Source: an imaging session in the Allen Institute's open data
# The visual cortex of a sitting mouse keeps reporting a nearly still image for minutes

This mouse was given a pattern of stripes that moved whenever it ran. For 82% of those 26 minutes it sat still, and so the stripes barely moved. One might expect the cortex to stop reporting a picture that hardly changes. Instead, a fifth of the neurons in primary visual cortex went on signalling where the stripes lay on the retina. The population located them to within about a degree, through fixations as long as three minutes.

The same cells explain part of what looks like a surprise signal when moving stripes suddenly stop. They also show how fragile the steady signal is: a brief intruding pattern nearly wipes it out for more than a second.

## The circuit and the experiment

Primary visual cortex (V1) receives the retinal image from the thalamus, chiefly in layer 4, and passes it to higher areas such as its lateral neighbour, LM. Classical "simple" cells fire when light and dark bars fall in particular places. "Complex" cells pool such inputs and care less about position. Both areas also receive signals about running and arousal. One theory holds that they use movement signals to predict visual motion and to flag errors in that prediction.

The recording comes from the Allen Institute's OpenScope project and followed 1,041 cell bodies in V1 and 965 in LM for 72 minutes. The mouse was a 100-day-old male, head-fixed on a wheel, in the first session of its series, with no reward. Each area was imaged 9.5 times a second at about 70, 200, 300 and 400 µm deep. The calcium indicator, a fast one confined largely to cell bodies (jGCaMP8s), labels both excitatory and inhibitory neurons. Activity is given as the percentage change in a cell's fluorescence, ΔF/F, and ± marks a standard error across trials.

The wheel drove a full-screen grating whose stripes repeated every 25°. At irregular intervals averaging 11 s, the grating halted, turned grey, or was replaced by a rotated, moving one, each time for 0.35 s. Later, prerecorded motion played regardless of what the mouse did. An identical series of 544 brief presentations, mostly gratings drifting in 14 directions, came before and after the coupled period. The mouse sat through 90% of the first series. Shortly before the second it began a 16-minute run of about 350 m, so the same cells saw the same sequence in two very different states.

The numbers below all come from this one session. Mechanisms are interpretations, and work by others is named as such.

## 1. V1 cells track where nearly motionless stripes fall on the retina

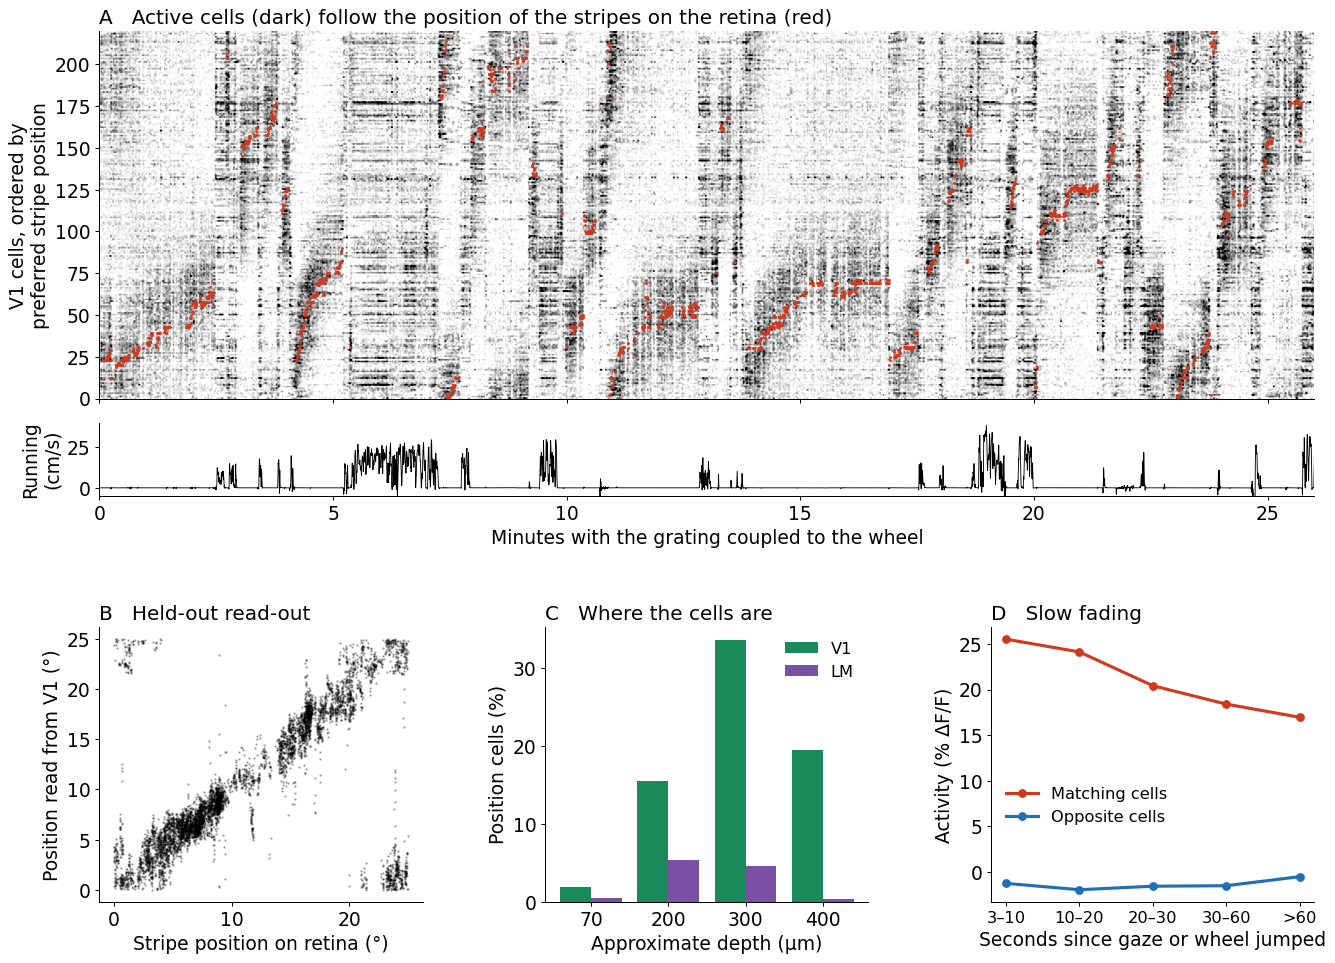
During 12 minutes of quiet sitting between interruptions, a band of activity lay across the V1 population (panel A). It crept from cell to cell as the eye and the wheel drifted, and jumped when either jumped. In 220 V1 cells (21%), the position of the stripes on the retina predicted more than a tenth of the variance in half-second averages of activity, in stretches of time not used to find the cell's preference. I call these position cells, although the property is graded and averaging over a full second admits about 30%. Almost no cell met that standard for the stripes' position on the screen alone, or for the direction of gaze alone. It took their combination.

A typical position cell differed by 22% ΔF/F between its best and worst stripe positions. Preferences covered the whole cycle, and neighbouring cells were no more alike than distant ones, which argues against stray screen light or a shared background glow. Together, V1 cells gave away the stripes' position with a median error of 0.9°, against 3.7° for the best fixed guess (panel B).

The scale of the eye movements was itself inferred from the cells. But the same preferences located still gratings flashed in the first series to 1.2°. During the long run they were consistently about 5° off, for unknown reasons.

Position cells were concentrated near the thalamic input (panel C). They made up 2% of V1 cells at 70 µm, 16% at 200 µm, 34% at 300 µm and 20% at 400 µm. In LM they were only 3%. Poor signal does not explain LM's shortage: among cells that responded reliably to a repeated noise movie, 23% were position cells in V1 and 4% in LM. LM had not lost the information, however. Its population still located the stripes to 1.2°.

These are very probably simple cells, and 300 µm is roughly the top of layer 4. Their scarcity in LM fits the classical idea that successive stages pool over position.

## 2. The image fades slowly and leaves a negative

At any moment some position cells matched the stripes, while others preferred the opposite arrangement of light and dark. Matching cells stood at 26% ΔF/F 3–10 s after a jump of the eye or wheel, and still at 17% after more than a minute (panel D). Opposite cells stayed near zero. After a minute the population was no less accurate, with an error of 0.7°.

Only five fixations lasted that long. The signal weakened in three of them and hardly changed in the two longest. The pupil narrowed meanwhile, so falling arousal may contribute to the fading.

Nor was the image perfectly stabilised. It drifted about 0.05° per second, some 40% of that from creep of the wheel and the rest from the eye. In the longest fixation, 183 s, it slid about 5° and was interrupted 14 times, which may have refreshed it. Yet matching cells stood at 16% even after 30–60 s with no interruption at all.

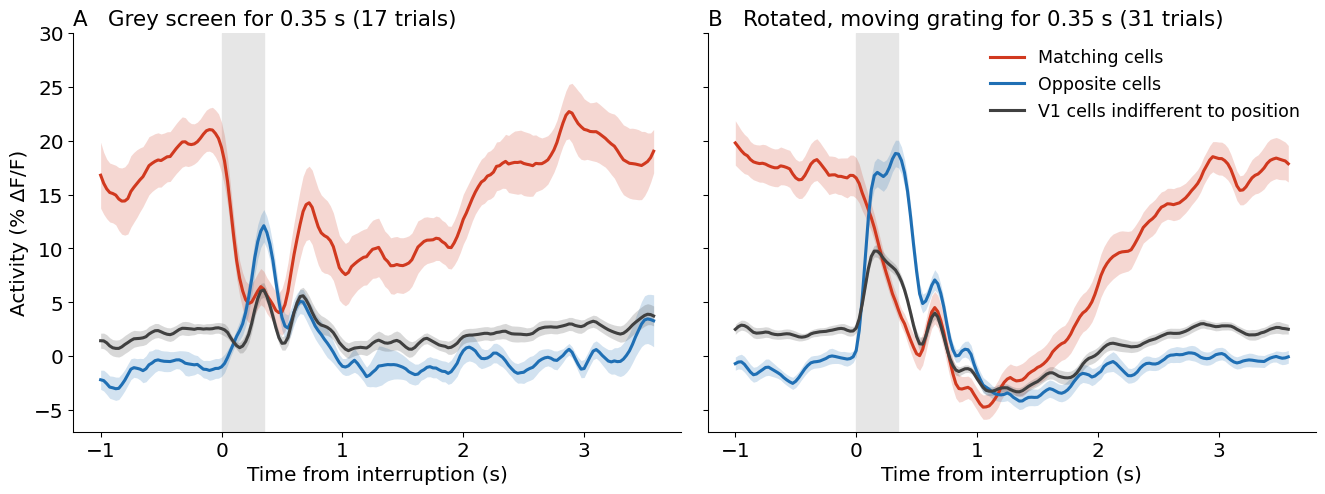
The pathway had nonetheless adapted, as became clear when the stripes vanished (panel A; bands show standard errors). On a plain grey screen, matching cells fell from 18% to 6% ΔF/F, while the previously quiet opposite cells rose from −1% to 11%. Opposite cells overtook matching cells in 14 of 17 trials, and rose higher than cells with intermediate preferences. For a moment V1 signalled a reversed grating that was not on the screen. The reversal was stronger when a rotated grating replaced the stripes: 18% in opposite cells against 5% in matching cells, with opposite cells ahead in 28 of 31 trials (panel B).

The reversal took time to build. On grey, opposite cells led by 2 ± 2% when the stripes had been in place for under 15 s, and by 11 ± 2% after more than 30 s.

This is the pattern expected of a negative afterimage. A likely cause is local adaptation in the retina or thalamus, which would make uniform grey look dark where a bright stripe had been. Adaptation within cortex could contribute, and nothing here shows what the mouse perceived.

## 3. A brief rotated grating nearly erases the image for over a second

After the rotated grating ended, the original stripes returned to their old place. V1 was slow to pick them up again. Between 0.9 and 1.7 s after the interruption began, matching cells averaged −2% ΔF/F and opposite cells −3%, although firing inferred from the calcium signal kept roughly a quarter of their usual difference. The difference was half restored at 2.1 s and 80% restored at 2.8 s. A grey interruption of equal length only halved the signal over the same interval.

The lull spread well beyond the position cells. Activity fell significantly in 64% of V1 cells and 39% of LM cells, and rose in 1% overall. The glow of the surrounding tissue dimmed too, and subtracting all of it leaves 34% and 24% suppressed. The population mean dropped by 5.1 ± 0.5% ΔF/F, falling in 29 of 31 trials, and inferred firing roughly halved. After grey, the drop was only 1.0 ± 0.4%.

Fatigue of the cells that had just fired is a poor explanation. Cells that the rotated grating had not excited were suppressed more often than those it had (59% against 41%), and larger bursts did not lead to deeper lulls. The wheel was still and the pupil changed by about 1%. Dimming by blood vessels might add to the overall dip, but could not remove the contrast between intermingled matching and opposite cells.

The lull was deep only in front of still stripes. It was 1.1 ± 0.4% when the sitting mouse watched moving stripes, and 0.8 ± 0.7% in the six trials during running. Because running also moved the stripes, its own effect is unknown. My guess is that a strong volley into a pathway adapted to a still image tips the thalamus and cortex into a slowly decaying inhibited state, during which even a steady input gets through poorly.

## 4. When the flow halts, V1 reports where the stripes stopped

V1 neurons are known to fire when visual flow stops during running. This has been read as an error between predicted and actual motion (Keller and colleagues, 2012). Muzzu and Saleem (2021) countered that cells preferring slow or static patterns, boosted by running, would do the same. The position cells offer a test. A signal that only compares speeds should not care where the stripes happen to stop, whereas a visual response should.

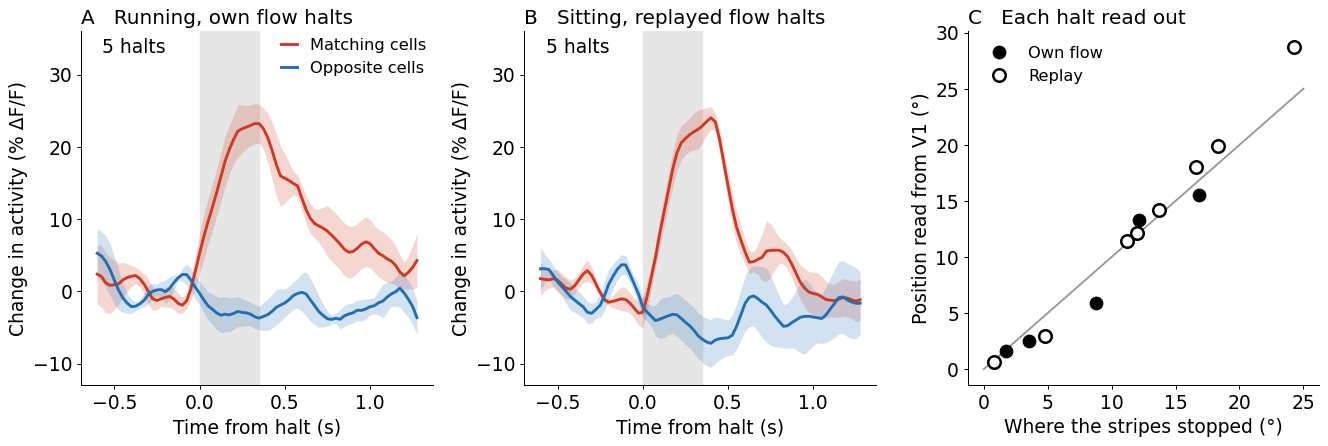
Only five of the 35 halts interrupted steady running. In these, position cells that matched the stopped stripes rose by 20 ± 3% ΔF/F, while opposite cells fell by 3 ± 2% (panel A). Five other halts interrupted replayed motion while the mouse sat, so that no movement of its own was contradicted. Matching cells rose just as much, by 21 ± 2% (panel B).

Matching cells beat opposite cells in all 13 halts of steady motion, counting three more during replay. Preferences measured during quiet sitting were enough to read the stopping place from a single halt, with a median error of 1.1°, against 6.2° for shuffled halts (p = 0.0003; panel C, where positions repeat every 25°).

Position cells supplied only about a quarter of V1's summed response to a halt during running, little more than their share of the cells. Cells indifferent to position also rose. But the whole V1 population responded about equally in the two situations: 4.5 ± 0.7% ΔF/F when running and 4.3 ± 1.0% when sitting. LM gave 1.4% in both.

In this mouse, then, part of the halt response is the still image switching on, and the rest also appeared without running. Five trials cannot exclude an additional motor error signal, and an animal with long experience of the coupling might differ.

## 5. A series of moving gratings excites V1 as a whole only during running

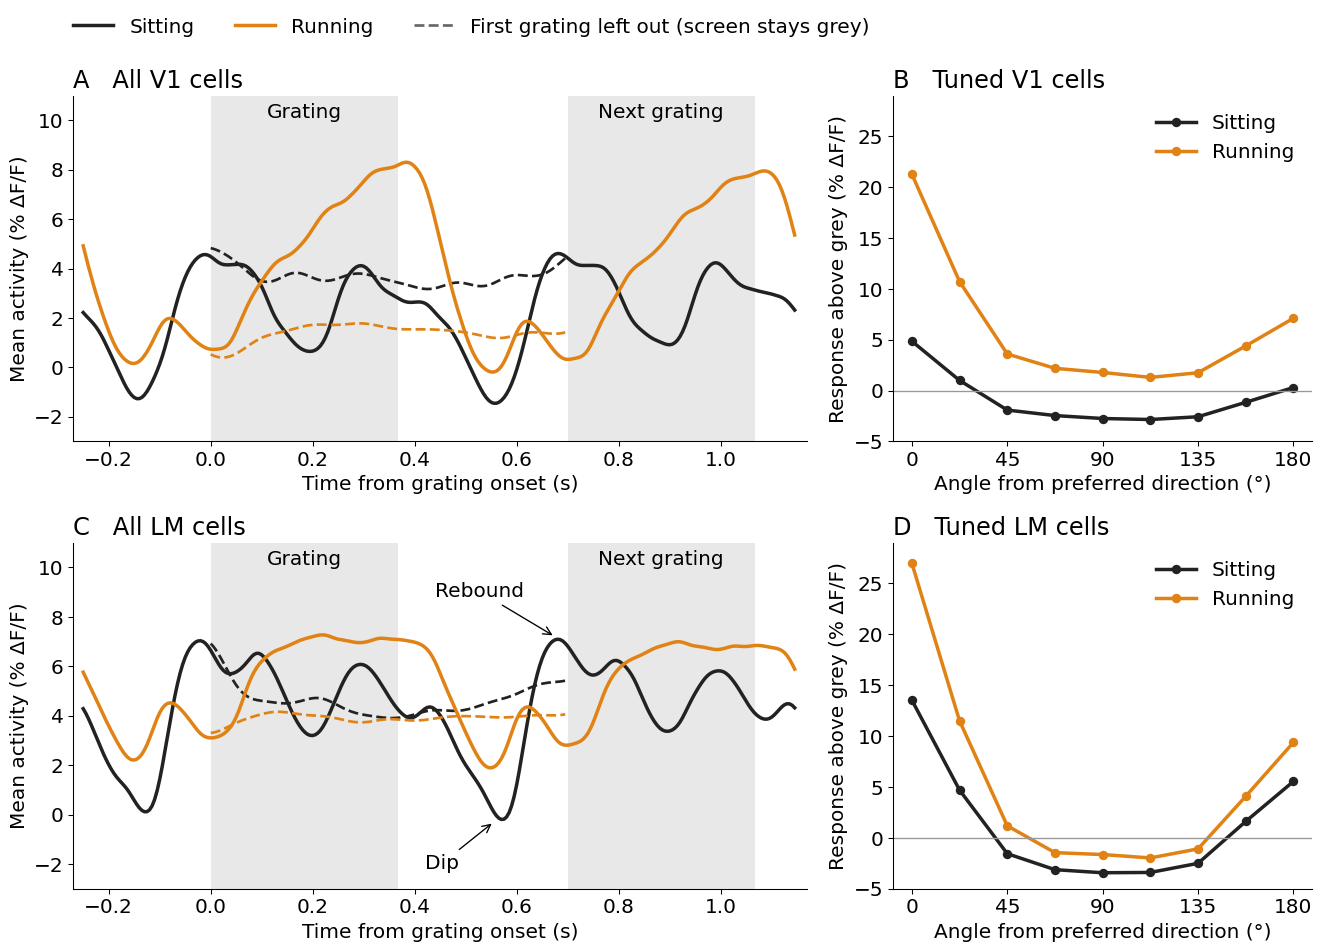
While the mouse sat, the brief full-screen drifting gratings of the series produced no net excitation in V1 (panel A). Across 388 presentations, mean activity was 1.4 ± 0.6% ΔF/F lower than when the grating was left out and the screen stayed grey (dashed lines). Only 8% of V1 cells were excited on average across directions, and 11% were suppressed. During running, the same 388 presentations raised activity by 4.4 ± 0.3%, exciting 48% of cells and suppressing 4%.

LM depended less on state. At a cell's preferred direction, judged on separate trials, running lifted the V1 response from 5% to 21% ΔF/F, and the LM response from 13% to 27% (panels B and D). In V1, directions at right angles to the preferred one stopped suppressing cells, though the slight excitation that replaced the suppression may be background glow. A simple multiplication of responses would have deepened the suppression instead.

The code for direction survived the change. The share of cells with detectable tuning rose from 53% to 82%, but the population identified which of 14 directions was shown in 95% of sitting trials and over 99% of running trials. Patterns learned during running still identified 90% of sitting trials.

Half an hour separated the two series, but elapsed time is an unlikely cause. Short runs within the first series already brought net excitation to V1 (about 3%, against only five grey trials). After the long run ended, V1's net response to the one direction then being shown fell from 4.3% to 0.1%. Running and arousal cannot be separated here, since the pupil was two-thirds wider during the run.

Large patterns are known to suppress V1 cells through their receptive-field surrounds, and running weakens that suppression (Ayaz and colleagues, 2013). In the sitting mouse, a full-screen moving grating may therefore recruit enough inhibition to cancel its own drive. Size cannot be the whole explanation, however. Still gratings flashed in the same series raised the sitting mouse's V1 by 2.9 ± 0.8%. Moving gratings raised it by 4.5 ± 0.6% when they replaced still stripes instead of grey.

## 6. The resting cortex dips and rebounds, mimicking anticipation

In the sitting mouse, both areas reached their highest activity just before each grating appeared (panels A and C above). This looks like a prediction, but it is an echo of the previous grating. Activity hit a trough 0.19–0.20 s after a grating vanished and rebounded to a peak at 0.31–0.32 s. The next grating happened to be due at 0.33 s.

When a grating was left out, there was no dip, and the rise before the next one shrank to a fifth or less. V1 simply stayed near its peak level throughout. And when the coupled stripes turned grey at unpredictable moments, V1 rebounded with the same 0.32 s delay. The onset of a grating set off a similar dip and recovery, so resting V1 pulsed twice per stimulus.

The rebound showed in 76% of cells, partly through shared background glow, and followed all 14 directions. From trough to peak it measured 6.3% ΔF/F in V1 and 7.5% in LM. Most of that was recovery from the dip: the peak exceeded the level on continued grey by only 1–2% in V1 and about 3% in LM. During running the swing was a third of the size and peaked about 60 ms earlier.

In other work, visual stimuli set off 3–5 Hz oscillations in mouse V1 (Einstein and colleagues, 2017), and rhythms in that range have been tied to the loop between thalamus and cortex (Nestvogel and McCormick, 2022). The dip and rebound may be one cycle of that rhythm, although the thalamus was not recorded.

The direction of the previous grating mattered little. Responses to a repeated direction were within about 10% of responses following a roughly perpendicular one, in both states. Lingering calcium could hide modest adaptation.

## 7. Shared activity at rest is part state and part picture

Sitting cells fluctuated together more than running cells. With slow swings set aside, the mean correlation of trial-to-trial variation between pairs was 0.064 against 0.020 within V1, 0.040 against 0.011 within LM, and 0.041 against 0.011 between the areas. Subtracting all background glow cut these values to about a third, but sitting still exceeded running.

Fast fluctuations shared across V1 depths followed arousal even without movement. Their power was about three times greater with the smallest pupils than with the widest, when it matched the level during running. The rebound obeyed this rule only in part. It stayed full-sized in 13 sitting trials with a wide pupil in the first series, but fell to about 2%, its running size, in 31 such trials after the long run.

In front of the still stripes, the largest shared pattern was a common rise and fall of 94% of cells, carrying 4.3% of the variance. Cells that followed it most closely also sank most in the lull after a rotated grating (r = 0.43). The lull may thus be an exaggerated form of a swing that the resting network makes on its own, although background glow, which closely tracked this pattern, could also link the two.

The second and third largest patterns carried 3.7% and 3.1%. They looked like spontaneous assemblies, groups of scattered cells that switched on together for tens of seconds and then gave way to others. But the position of the stripes on the retina explained about three-quarters of each. By comparison, a shared preference for direction of motion predicted little about which cells were active together (r below 0.1).

The session had no long blank period, so activity without any stimulus could not be measured. What it does show is that two of the three strongest patterns in a seemingly idle cortex were the picture on the screen, shifted by the animal's own movements of eye and wheel.

